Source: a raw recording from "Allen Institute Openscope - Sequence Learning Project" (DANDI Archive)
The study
Head-fixed mice on a running wheel passively watch three 2 s greyscale natural movie clips (A, B, C) while a multi-plane two-photon microscope images four visual cortical areas at two depths each. It asks whether cortical neurons come to predict a trained A-B-C sequence, and whether this is common to several areas.

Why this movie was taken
It is one excerpt of many, from a random-order session (clips plus grey screen) 60 min in, with three A-B-C training sessions on record; random sessions before and after training allow comparison. Awake male mouse 683238, 108 days old, Cux2-CreERT2;Camk2a-tTA;Ai93: GCaMP6f in upper-layer excitatory neurons brightens when a cell fires. Lateromedial visual cortex (LM), one plane, 151 µm deep. Left: fluorescence. Right: dF/F against each pixel's median in this clip, 0 to +41%; flickering speckle is noise. 142 frames over 59.32 s, about 0.42 s apart, each averaging 4 raw frames; motion-corrected, cropped, shrunk, smoothed; 1.17 µm pixels. Running speed is 0 throughout. Onsets (s): grey -1.2, 0.8, 2.8, 8.8, 20.8, 28.8, 44.8, 52.8, 58.8; A 6.8, 12.8, 16.8, 22.8, 26.8, 38.8, 40.8, 46.8, 54.8; B 4.8, 24.8, 30.8, 32.8, 34.8, 36.8, 42.8, 48.8, 50.8; C 10.8, 14.8, 18.8, 56.8. Unselected, so possibly uneventful.

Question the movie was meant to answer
Does activity in this LM field change over time, where, and does any change relate to particular clips or grey screen?

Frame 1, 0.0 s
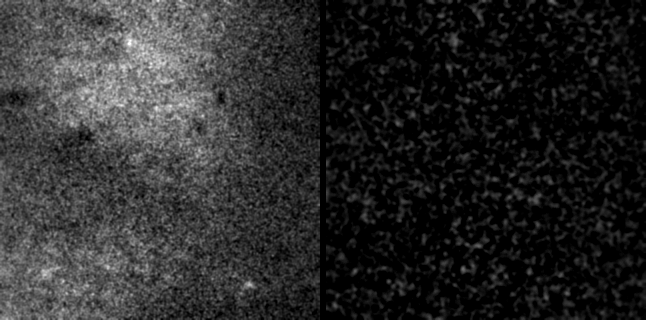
This field lies 151 µm deep in lateromedial visual cortex, in layer 2/3, where excitatory neurons receive input from primary visual cortex and exchange signals with neighbouring areas. When one of these pyramidal cells fires, calcium enters through voltage-gated channels and binds GCaMP6f, so its fluorescence rises within tens to hundreds of milliseconds and decays over several hundred more. At about 0.42 s per frame, single spikes blur together, and mainly bursts should stand out. Their intermingled dendrites and axons, the neuropil, carry the same sensor and report local population activity.

The experiment asks whether these cells respond selectively to clips A, B or C. Because the order here is random, any response should follow the clip itself or the animal's state, rather than a predictable sequence.

The mouse is stationary and has viewed grey for 1.2 s. Diffuse neuropil fluorescence dominates, uneven across the tissue, with a few compact bright spots that may be somata or processes. The dark gaps are probably blood vessels, which lack the sensor. The dF/F shows essentially only noise; a faint patch over one bright spot could be weak activity, but one frame cannot establish that. The local population therefore appears near baseline, though sparse firing could go undetected.

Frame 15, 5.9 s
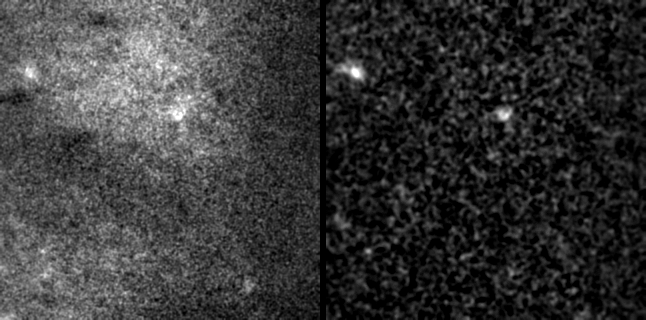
Two neurons have probably just fired bursts, about 1.1 s after clip B replaced the grey screen. No soma-sized response appears through the grey period or 0.2 s into B. By 5.9 s, two compact spots well above the noise have appeared, one beside the vessel at the field's edge and one within the bright neuropil. Both are about soma-sized, and the second has a hint of a dim centre, as expected when GCaMP6f is excluded from the nucleus.

A weaker rise spreads across the field from 5.5 s, but the dark gaps, which are probably vessels and lack the sensor, brighten along with the tissue. Screen light reaching the detector as the clip brightens therefore probably explains most of it, rather than calcium in dendrites and axons. The two spots stand above that haze and fit sparse coding: in V1 of awake mice, only about 1.5% of layer 2/3 neurons respond to a given natural image [PMC7018721]. One B presentation cannot separate clip selectivity from spontaneous firing or arousal.

The persistent spot near the opposite corner shows little dF/F, so its brightness probably reflects baseline sensor fluorescence rather than firing.

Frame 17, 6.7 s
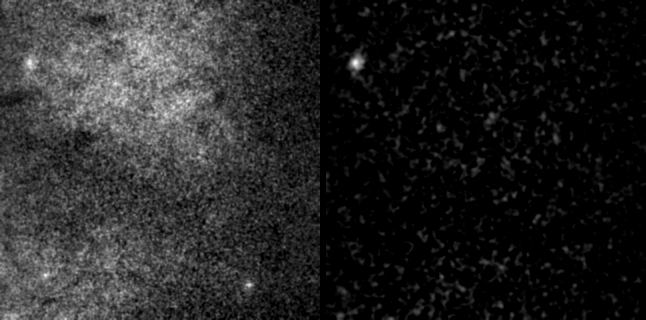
Firing narrows to one strong focus late in clip B. By 6.3 s the mid-field spot has faded almost to noise and the spot beside the edge vessel is a dim patch at less than half its 5.9 s signal. Loss within one 0.42 s step is ordinary for this sensor: in another GCaMP6f transgenic line the half-decay time is about 0.14 s [PMC4177405]. Both spots therefore fit brief bursts followed by calcium clearance.

At 6.7 s, 1.9 s into B, a soma-sized focus brightens near the vessel, but roughly 13 µm, or one soma diameter, from the 5.9 s position, while the vessel and the opposite-corner spot have not moved. A neighbouring neuron has therefore probably fired, rather than the first bursting again.

The weak field-wide signal falls below its grey-screen level by 6.7 s, and the probable vessel gaps dim too. That follows the light of the clip better than calcium being cleared from the neuropil.

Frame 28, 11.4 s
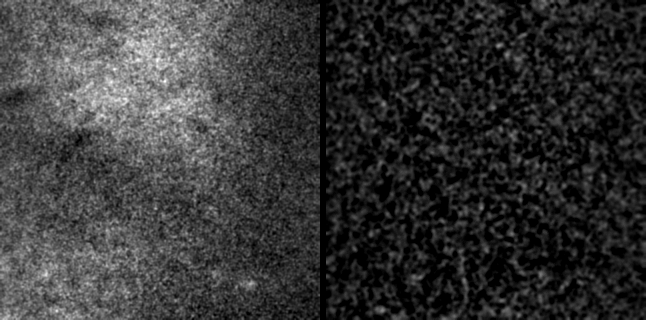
One neuron fires strongly midway through clip A, and the population is then quiet through grey and into C. The focus beside the edge vessel lingers at 7.2 s and has gone by 7.6 s, as expected from a brief burst and calcium clearance. At 8.0 s, 1.2 s into A, a soma-sized cell on the far flank of the bright neuropil brightens sharply, by about 25% over its surroundings. It leaves only a faint trace at 8.4 s, so it probably fired one short burst. A weaker focus cut by the far field edge brightens in the same frame and could be a second cell or a process. One presentation cannot say whether either responds to A.

Field-wide dF/F almost vanishes at 8.4 s, late in A, returns under grey by 9.3 s and climbs again by 11.4 s, 0.6 s into C. The probable vessel gaps follow the same course, so this probably tracks screen light entering the detector rather than neuropil calcium.

No soma-sized response appears from 8.8 to 11.4 s. Faint patches at 10.5 s are too brief and weak to call firing.

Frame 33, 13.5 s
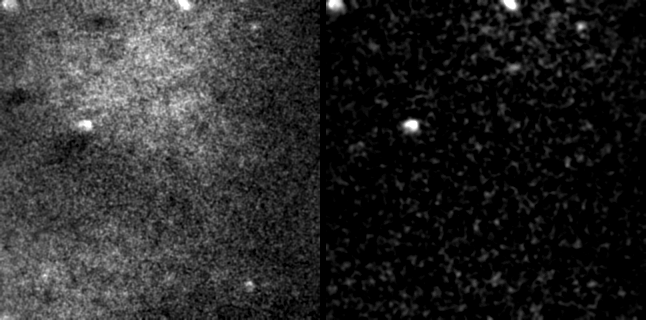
Several neurons now fire strongly one after another, across the switch from clip C to A, giving the clearest cellular activity so far. C evokes no obvious soma-sized response until 12.2 s, when faint patches appear near the persistent opposite-corner spot. By 12.6 s, 1.8 s into C, two compact foci stand out there, and a cell cut by the near corner has begun to brighten. One of the two foci has nearly vanished and the other has weakened by 13.0 s.

At 13.0 s, 0.2 s after A begins, other cells light up beside the central dark gap, within the bright neuropil and along the field edge, while the near-corner cell peaks. At 13.5 s the neuropil cell has faded, the gap-side and edge cells stay bright, and a weaker focus appears. These staggered time courses, with vessels and the persistent spot steady, favour separate bursts over a depth shift. The first foci precede A; the rest could reflect late C, A onset or spontaneous activity.

At 13.0 s the bright neuropil also rises well above what the probable vessel gaps show. Unlike the earlier field-wide changes, that points to real calcium entry in local dendrites and axons alongside the active somata.

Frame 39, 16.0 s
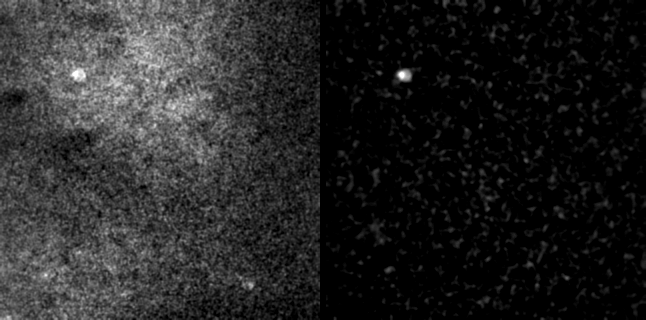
A cluster of neurons in the bright neuropil fires midway through clip A, and one of them goes on to give the strongest, longest response so far. At 13.9 s, 1.1 s into A, four foci appear there as the edge and gap-side cells fade. By 14.3 s two have vanished and another is dim, while the fourth, only weak at first, has become intensely bright. It stays bright at 14.7 s, then declines stepwise through 16.0 s without any strong rebound when C starts at 14.8 s.

That rise and slow fall suggest a sustained burst late in A followed by calcium clearance, probably with continued spiking. Its neighbours fired more briefly. The far-flank neuron that fired 1.2 s into the first A stays silent, but the focus at the far field edge brightens again at 13.9 s, within 0.1 s of the same point in the clip. A particular moment in A may therefore drive firing, through partly different cells each time; network state or spontaneous activity could still contribute.

Diffuse dF/F drops at 14.3 s, late in A, and surges at 15.6 s, early in C, as it did in the first A and C. It therefore seems to follow the clip's light rather than the neuropil.

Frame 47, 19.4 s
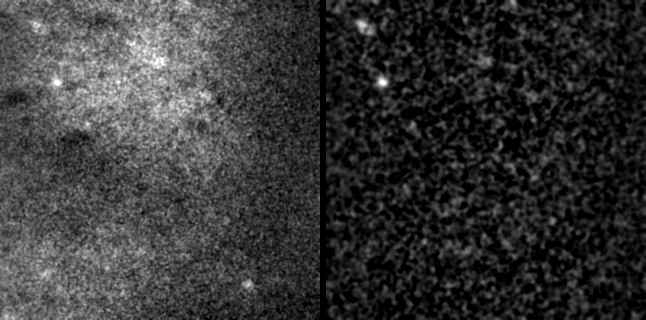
The brightest neuropil neuron fires strongly again late in clip A, so its response recurs at nearly the same moment of the clip. Its earlier signal persists at 16.4 s, too long for GCaMP6f decay alone, so it probably kept spiking into C. It is dim at 17.2 s, 0.4 s into A, recovers by 17.7 s and peaks from 18.1 s, 1.3 s into A, close to the 1.5 s delay of its previous surge. A second neuropil neuron fires with it at 18.1 s and is the same cell that flashed at 13.9 s, so two neurons now repeat about 1.1 to 1.5 s into successive A clips. A focus on the far flank, close to the 8.0 s cell, and the gap-side cell respond more weakly. The first A did not recruit the two repeating neurons, so their response is unreliable or depends on network state.

By 18.9 s the brightest cell has faded, while the gap-side cell and the field-edge cell are active as C begins. By 19.4 s those have dimmed and two other foci appear, one of them a cell that also fired at 13.9 s. Vessels stay steady, arguing against a depth shift; the diffuse rise at 19.4 s comes 0.6 s into C, as in earlier C clips, and probably follows screen light.

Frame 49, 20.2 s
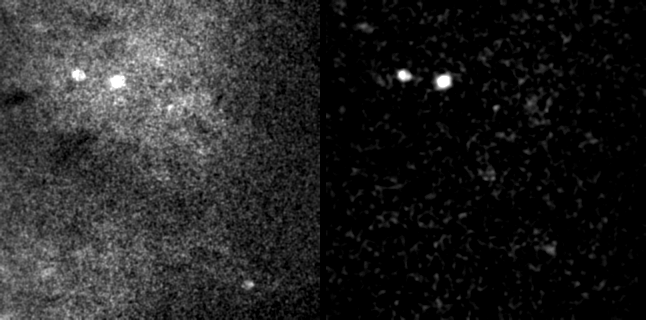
Activity passes rapidly among neighbouring neurons midway through clip C, and one neuron in the bright neuropil fires strongly across consecutive frames. That cell is absent from the dF/F at 19.4 s, exceeds the display ceiling by 19.8 s, 1.0 s into C, and is still bright in the same place at 20.2 s, so it probably fired a burst or kept spiking. The compact cell nearer the edge vessel stays active at 19.8 s but vanishes by 20.2 s, when another soma brightens between the two. That soma is the neuron that surged late in the last two A clips, now firing 1.4 s into C, so it is not driven by A alone. Both remaining cells hold still, which rules out sideways drift.

Losing a bright cell within 0.42 s fits ordinary GCaMP6f clearance after a short burst. The field-wide dF/F drop late in C probably follows screen light.

No earlier C clip recruited this pair afresh, although the A-responsive neuron carried signal into the second C. Selectivity for C is therefore unproven, and spontaneous or state-dependent firing fits as well.

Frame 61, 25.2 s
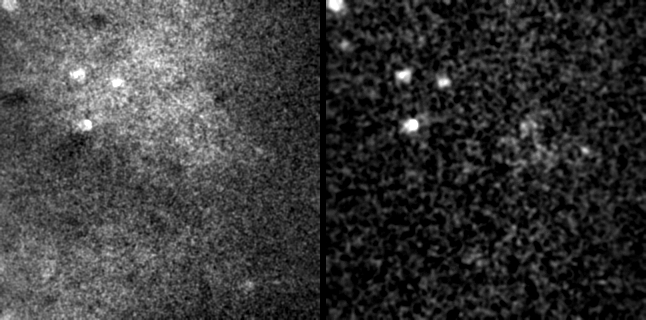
The local neurons fall quiet under grey, then the neuron that surged in earlier A clips fires strongly again during A, before activity spreads to others as B begins. Both cells active at 20.2 s have lost their signal by 21.0 s, 0.2 s into grey, and no cell clearly responds through 22.7 s. The A-responsive neuron is bright by 23.6 s, 0.8 s into A, and stronger still at 24.4 s, suggesting a burst or continued spiking. It sits in the same place as at 14.3 and 18.1 s, so one neuron has now fired during three successive A clips, which makes a response to A more likely than chance spontaneous bursts. Its neuropil neighbour and the focus at the far field edge brighten weakly at 24.0 s, 1.2 s into A.

The neighbour is strongly active by 24.8 s. At 25.2 s, 0.4 s into B, the A-responsive neuron has dimmed while its neighbour, the gap-side cell and the near-corner cell are active. Gap-side and edge cells also fired near the 12.8 and 18.8 s clip changes, so new-clip onset may drive them, though other switches did not. The field-wide rise at 25.2 s is partly screen light, but the bright neuropil gains more than the dark areas do, so local processes are probably active too.

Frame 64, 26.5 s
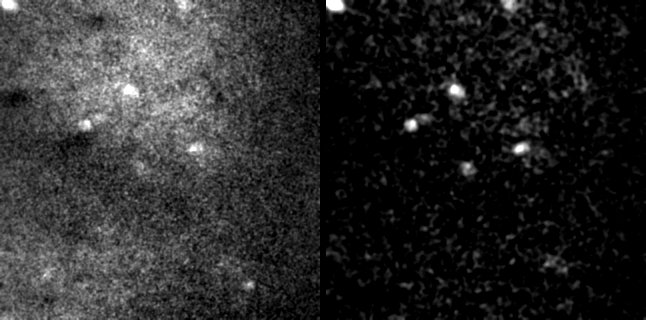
Clip B is accompanied by sustained activity in the gap-side neuron while other neurons join or drop out around it. That cell dims at 25.7 s, rebrightens at 26.1 s and is still active at 26.5 s, 1.7 s into B. It probably spikes repeatedly, so the onset drive I suggested earlier cannot be the whole explanation. The near-corner cell also dips and recovers, reaching its brightest at 26.5 s, and the field-edge cell joins at 26.1 s.

The A-responsive neuron falls silent by 25.7 s as its neuropil neighbour peaks. That neighbour fades by 26.1 s, and at 26.5 s a focus about one soma away is bright. Because the gap-side cell has not moved, this is probably a different neuron. A ring-like soma beyond the gap appears at 26.1 s and persists, and a cell across the neuropil fires by 26.5 s.

At 26.1 s the bright neuropil rises far above the dark areas, so this ensemble probably includes many local dendrites and axons as well as the visible somata. The first B evoked far fewer active cells, so network state may matter as much as the clip. The drop in field-wide dF/F at 26.5 s, late in B, is probably mostly screen light.

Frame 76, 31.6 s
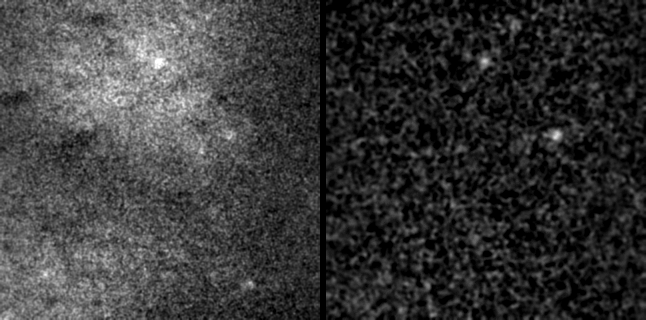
The active ensemble collapses as clip A replaces B, but the A-responsive neuron fires again during the clip. By 27.3 s, 0.5 s into A, most neuropil cells have fallen silent, while the gap-side and near-corner neurons stay bright and the A-responsive neuron begins to brighten between them. At 27.8 s, 1.0 s into A, it exceeds the display ceiling as the gap-side cell fades, and by 28.2 s only a faint trace is left. That single-frame peak suggests a shorter burst than before. This is the fourth A clip in a row in which the same neuron fires, which strengthens its link to A.

At 29.0 s, 0.2 s into grey, the gap-side cell and a neuropil neuron near it are weakly active, probably from spikes late in A or at its offset. The field is nearly quiet by 29.9 s, but a different neuropil neuron is strongly bright by 30.7 s, just before B starts. This burst arose under grey, so it is probably spontaneous or state-driven. Its calcium signal is fading by 31.6 s, as a cell across the neuropil from the gap becomes active, 0.8 s into B.

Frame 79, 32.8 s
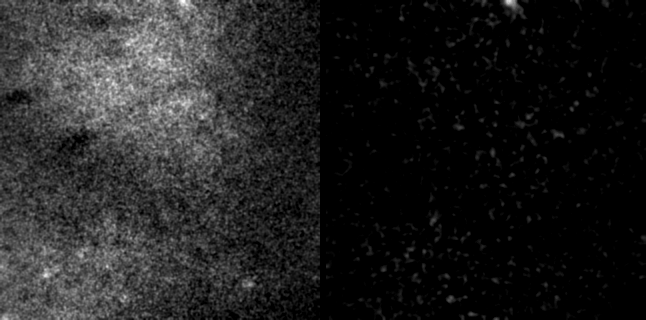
Activity keeps passing from cell to cell through the rest of clip B, ending in a response at the field edge just as B repeats. The neuropil neuron that burst under grey has lost its signal by 32.0 s. The cell across the neuropil from the gap holds its calcium then, 1.2 s into B, but is lost in the noise by 32.4 s, as expected when a short burst ends and GCaMP6f clears.

At 32.4 s a few weak foci appear, one in the neuropil and others near the persistent spot opposite the gap. They last a single frame, so any firing was brief. At 32.8 s the neuron cut by the field edge brightens again. It had also fired near the clip changes at 13.0 and 18.9 s and with the ensemble at 26.1 to 27.3 s. The second B starts at that moment, and with 0.42 s averaging neither late B nor clip onset can be separated as the cause. The steady vessels and persistent spots argue against sideways drift.

The field-wide dF/F drop falls at the end of B, as in earlier B clips, and probably follows screen light.

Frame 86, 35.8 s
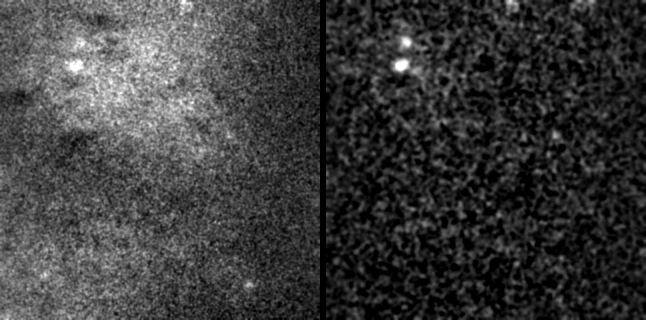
Repeating clip B drives no strong, steady response. The field is mostly quiet through the second B, then two neighbouring neurons in the bright neuropil fire together 1.0 s into the third. Neither stands out at 35.3 s, but by 35.8 s both are active, one intensely, while the vessels and opposite-corner spot stay in place. That favours two bursts over sideways drift. The weaker cell may match a faint patch seen at 34.5 s. No such pair is clear 0.9 s into the second B, so these cells respond unreliably or depend on network state. A faint focus does appear beside the edge vessel at 33.7 to 34.1 s, 0.9 to 1.3 s into that second B, in the same place and at the same delay as the 5.9 s cell, so that neuron may respond weakly to B.

The field-edge neuron weakens by 33.2 s, then flashes again at 34.9 s, 0.1 s into the third B. Both flashes fall at a B-to-B switch, hinting at firing late in B or at its restart. Losing the signal within a frame is ordinary GCaMP6f clearance, but the cell is cropped by the field edge, so slight motion could still exaggerate its flashes.

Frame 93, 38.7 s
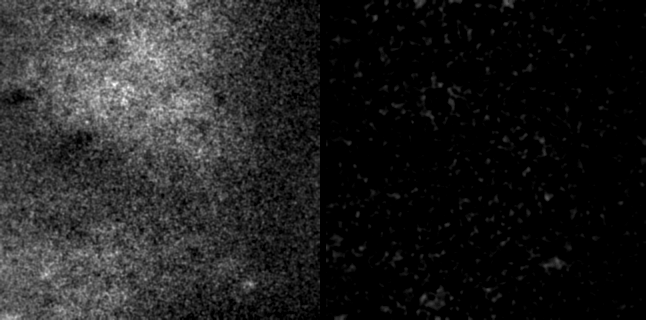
Firing passes to another neuron late in the third clip B, then the neuropil population falls nearly silent through the fourth. By 36.2 s the earlier pair has shrunk to faint traces, as expected from calcium clearance, while a cell deeper in the bright neuropil is intensely active. It holds that signal at 36.6 s, 1.8 s into B, and leaves only a weak residue at 37.0 s, so it probably fired a burst whose calcium was then cleared.

At comparable times in the fourth B, 37.9 to 38.7 s, no strong burst appears, consistent with unreliable responses, adaptation to the repeated clip or changing network state. Only a faint focus beside the edge vessel rises at 37.9 s, 1.1 s into B, where a neuron fired at the same delay in the first B.

The field-edge neuron, faintly visible at 35.8 s, flashes again at 37.0 s, 0.2 s into the fourth B. This third flash near a B-to-B switch strengthens a link to late B or clip onset, though its cropped position still allows a motion effect. The weak patches at 38.7 s are too faint to call firing.

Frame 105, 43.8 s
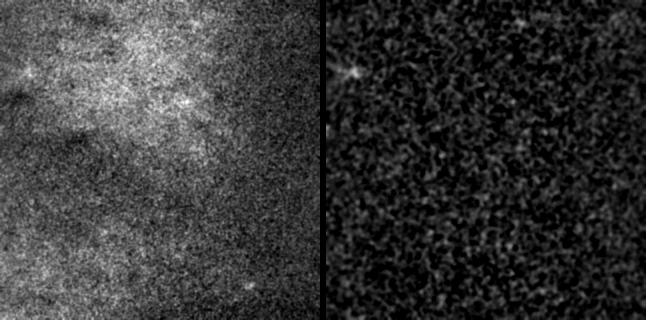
Neurons fire strongly midway and late in both successive A clips, and several of them are cells that fired in earlier A clips. In the first A the population is nearly quiet at 39.5 s, then two cells brighten at 40.0 s, 1.2 s in. One is the far-flank neuron that fired 1.2 s into the very first A; the other, in the neuropil, becomes intensely bright by 40.4 s. Its signal is down to a trace by 41.2 s, consistent with a short burst and calcium clearance. At 42.1 s, 1.3 s into the second A, the far-flank neuron fires again, together with the second neuropil neuron that flashed at 13.9 and 18.1 s. The focus at the far field edge also brightens, as it did at 8.0, 13.9 and 24.0 s. Only the brightest neuropil neuron, which fired in the four preceding A clips, stays silent. A moment 1.1 to 1.3 s into A thus seems to drive a small group of neurons, each on some presentations only.

These cells have lost nearly all their dF/F by 42.9 s, just into B, when a weak focus remains beside the central gap. At 43.8 s, 1.0 s into B, a dim cell appears beside the edge vessel, in the same place and at the same delay as at 5.9 s, so it is probably the same neuron responding to B.

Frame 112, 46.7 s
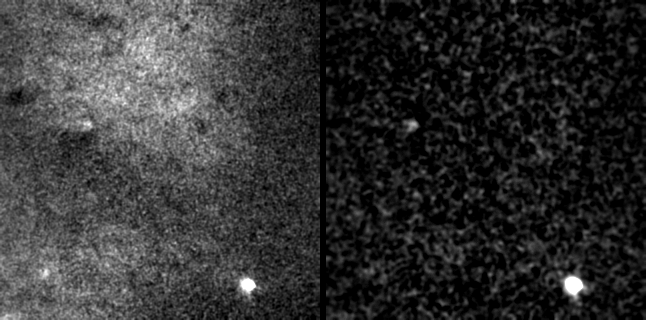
The spot in the opposite corner now proves to be a living, firing neuron, or a process of one, and its strongest event comes under grey with no clip to drive it. It is as dim as before at 45.9 s, exceeds the display ceiling by 46.3 s, 1.5 s after grey onset, and stays there at 46.7 s, just before A starts. It has not moved and the vessels are steady, so a strong burst is likelier than a depth shift. A faint line of raised dF/F running from it at 46.3 s is probably a dendrite filling with calcium. I treated this spot as merely baseline fluorescence; it is also excitable.

The vessel-side cell holds its signal at 44.2 s and is lost in the field-wide drop at 44.6 s. By 45.4 s, 0.6 s into grey, the gap-side cell and an edge cell are active; both fade by 45.9 s, and the gap-side cell weakly recovers by 46.7 s. These could follow B's offset, but the corner burst is later and more likely spontaneous.

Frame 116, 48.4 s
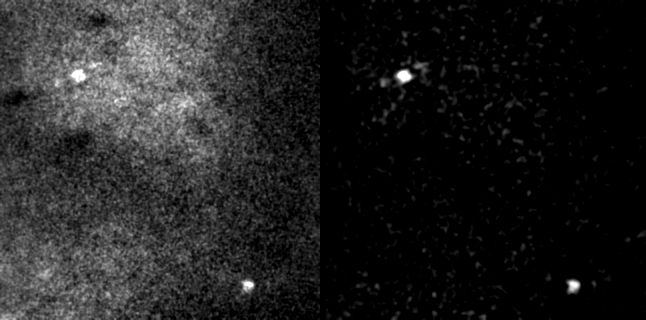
The brightest neuropil neuron, which fired in four earlier A clips, fires strongly late in A again, while the opposite-corner cell slowly recovers from its burst under grey. The corner cell's calcium signal shrinks over the 1.7 s from 46.7 s but remains bright at 48.4 s. That outlasts GCaMP6f decay after a brief burst many times over, so it probably kept spiking, perhaps with heavy calcium loading.

The gap-side cell stays weakly active at 47.1 s and is lost by 47.5 s, when a cell on the neuropil's far flank brightens, 0.7 s into A; it dims by 48.0 s. It lies where a weak focus appeared in A at 18.1 s, about half a soma from the far-flank neuron of other A clips. At 48.4 s, 1.6 s into A, the brightest neuropil neuron exceeds the display ceiling, flanked by faint strands that may be its dendrites. A weaker focus at 48.0 s lay about one soma away, where one strand now appears, so it could be a dendrite or a neighbouring cell.

This neuron was silent in the two preceding A clips, so its response to late A recurs but is unreliable. Low diffuse dF/F at 48.4 s repeats the dip seen late in other A clips and probably follows screen light.

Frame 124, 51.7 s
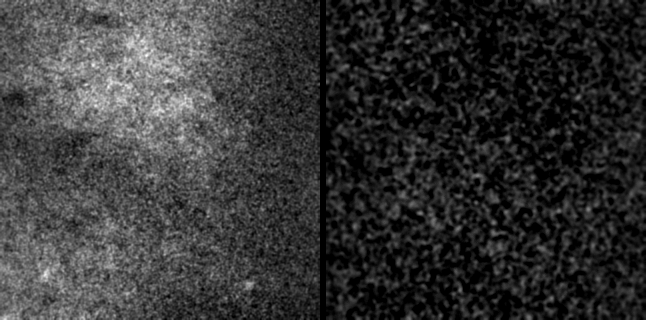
The local neurons fall silent as clip B replaces A, and two B clips in a row fail to recruit them strongly. The A-responsive neuron that surged late in A is still bright but dimming at 48.8 s, as B begins, and the opposite-corner cell dims alongside it. By 49.6 s the neuropil neuron is lost in noise and the corner cell has at most a trace, returning to its dim resting fluorescence. Both probably stopped bursting, leaving pumps and buffers to clear their calcium.

No strong burst appears at 50.1 or 50.5 s, well into B. The vessel-side cell stays silent at 50.1 s, 1.3 s in, so its B response is unreliable. At 51.3 s, 0.5 s into the second B, a small focus beyond the central gap, toward the opposite-corner cell, rises weakly and is gone by 51.7 s, so any firing was brief. An earlier B accompanied sustained ensemble activity, so network state or adaptation may shape the response to B as much as the clip does. The diffuse dF/F dips late in the first B and rises early in the second, as in earlier B clips, following screen light rather than the neuropil.

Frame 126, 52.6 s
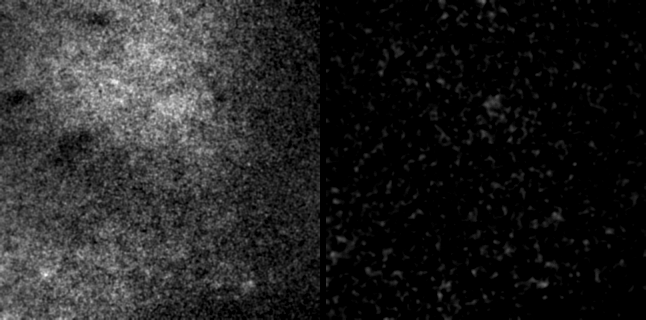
The local neurons stay nearly silent through the rest of the second B clip, so two successive B presentations pass without a strong burst. A faint focus beside the edge vessel at 52.2 s, 1.4 s into B, is gone by 52.6 s. Although weak, it lies exactly where the vessel-side cell fired 1.0 to 1.1 s into earlier B clips, so it is probably a small response of that neuron. At 52.6 s, 0.2 s before grey, a soma-sized patch in the bright neuropil stands slightly above its surroundings. It could be a few spikes in one neuron, but it is far weaker than the earlier bursts, and one frame cannot establish firing.

Diffuse dF/F collapses within one frame at 52.6 s, 1.8 s into B, as it has late in other B clips, so the screen's falling light is likelier than sudden neuropil silence. Sparse spiking could go undetected: in this transgenic cross and similar lines, most one- and two-spike events are missed under population-imaging conditions [PMC8060029]. Even so, the quiet fits adaptation or a less active network state.

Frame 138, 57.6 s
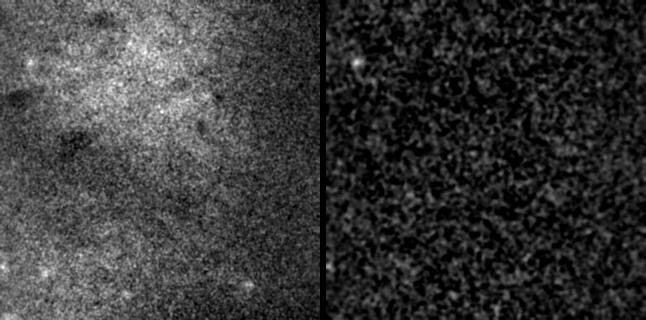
Firing resumes sparsely and moves between different neurons, with no strong shared response to grey, A or C. At 53.4 s, 0.6 s into grey, a cell near the edge vessel and another in the bright neuropil are active. The first is lost by 53.9 s, when the second peaks; it then dims by 54.3 s. Brief bursts followed by calcium clearance fit both, and they could follow B's offset or be spontaneous. The neuropil cell is the one that fired in C at 19.8 s and again as B began at 24.8 s, so no single clip explains it.

At 56.0 s, 1.2 s into A, a compact cell beyond the neuropil's far flank is bright and a faint patch lies near the central gap, away from the gap-side cell. The focus at the far field edge also brightens weakly, its fifth appearance at this moment of A. The brightest neuropil neuron and its usual partner stay silent, so this A recruits the group poorly. All have faded as C begins.

At 57.6 s, 0.8 s into C, a soma-sized focus brightens strongly beside the edge vessel, where a neuron fired late in B at 6.7 s, so it is probably the same cell. Dark, cell-sized gaps also emerge in the neuropil; a depth shift may therefore contribute.

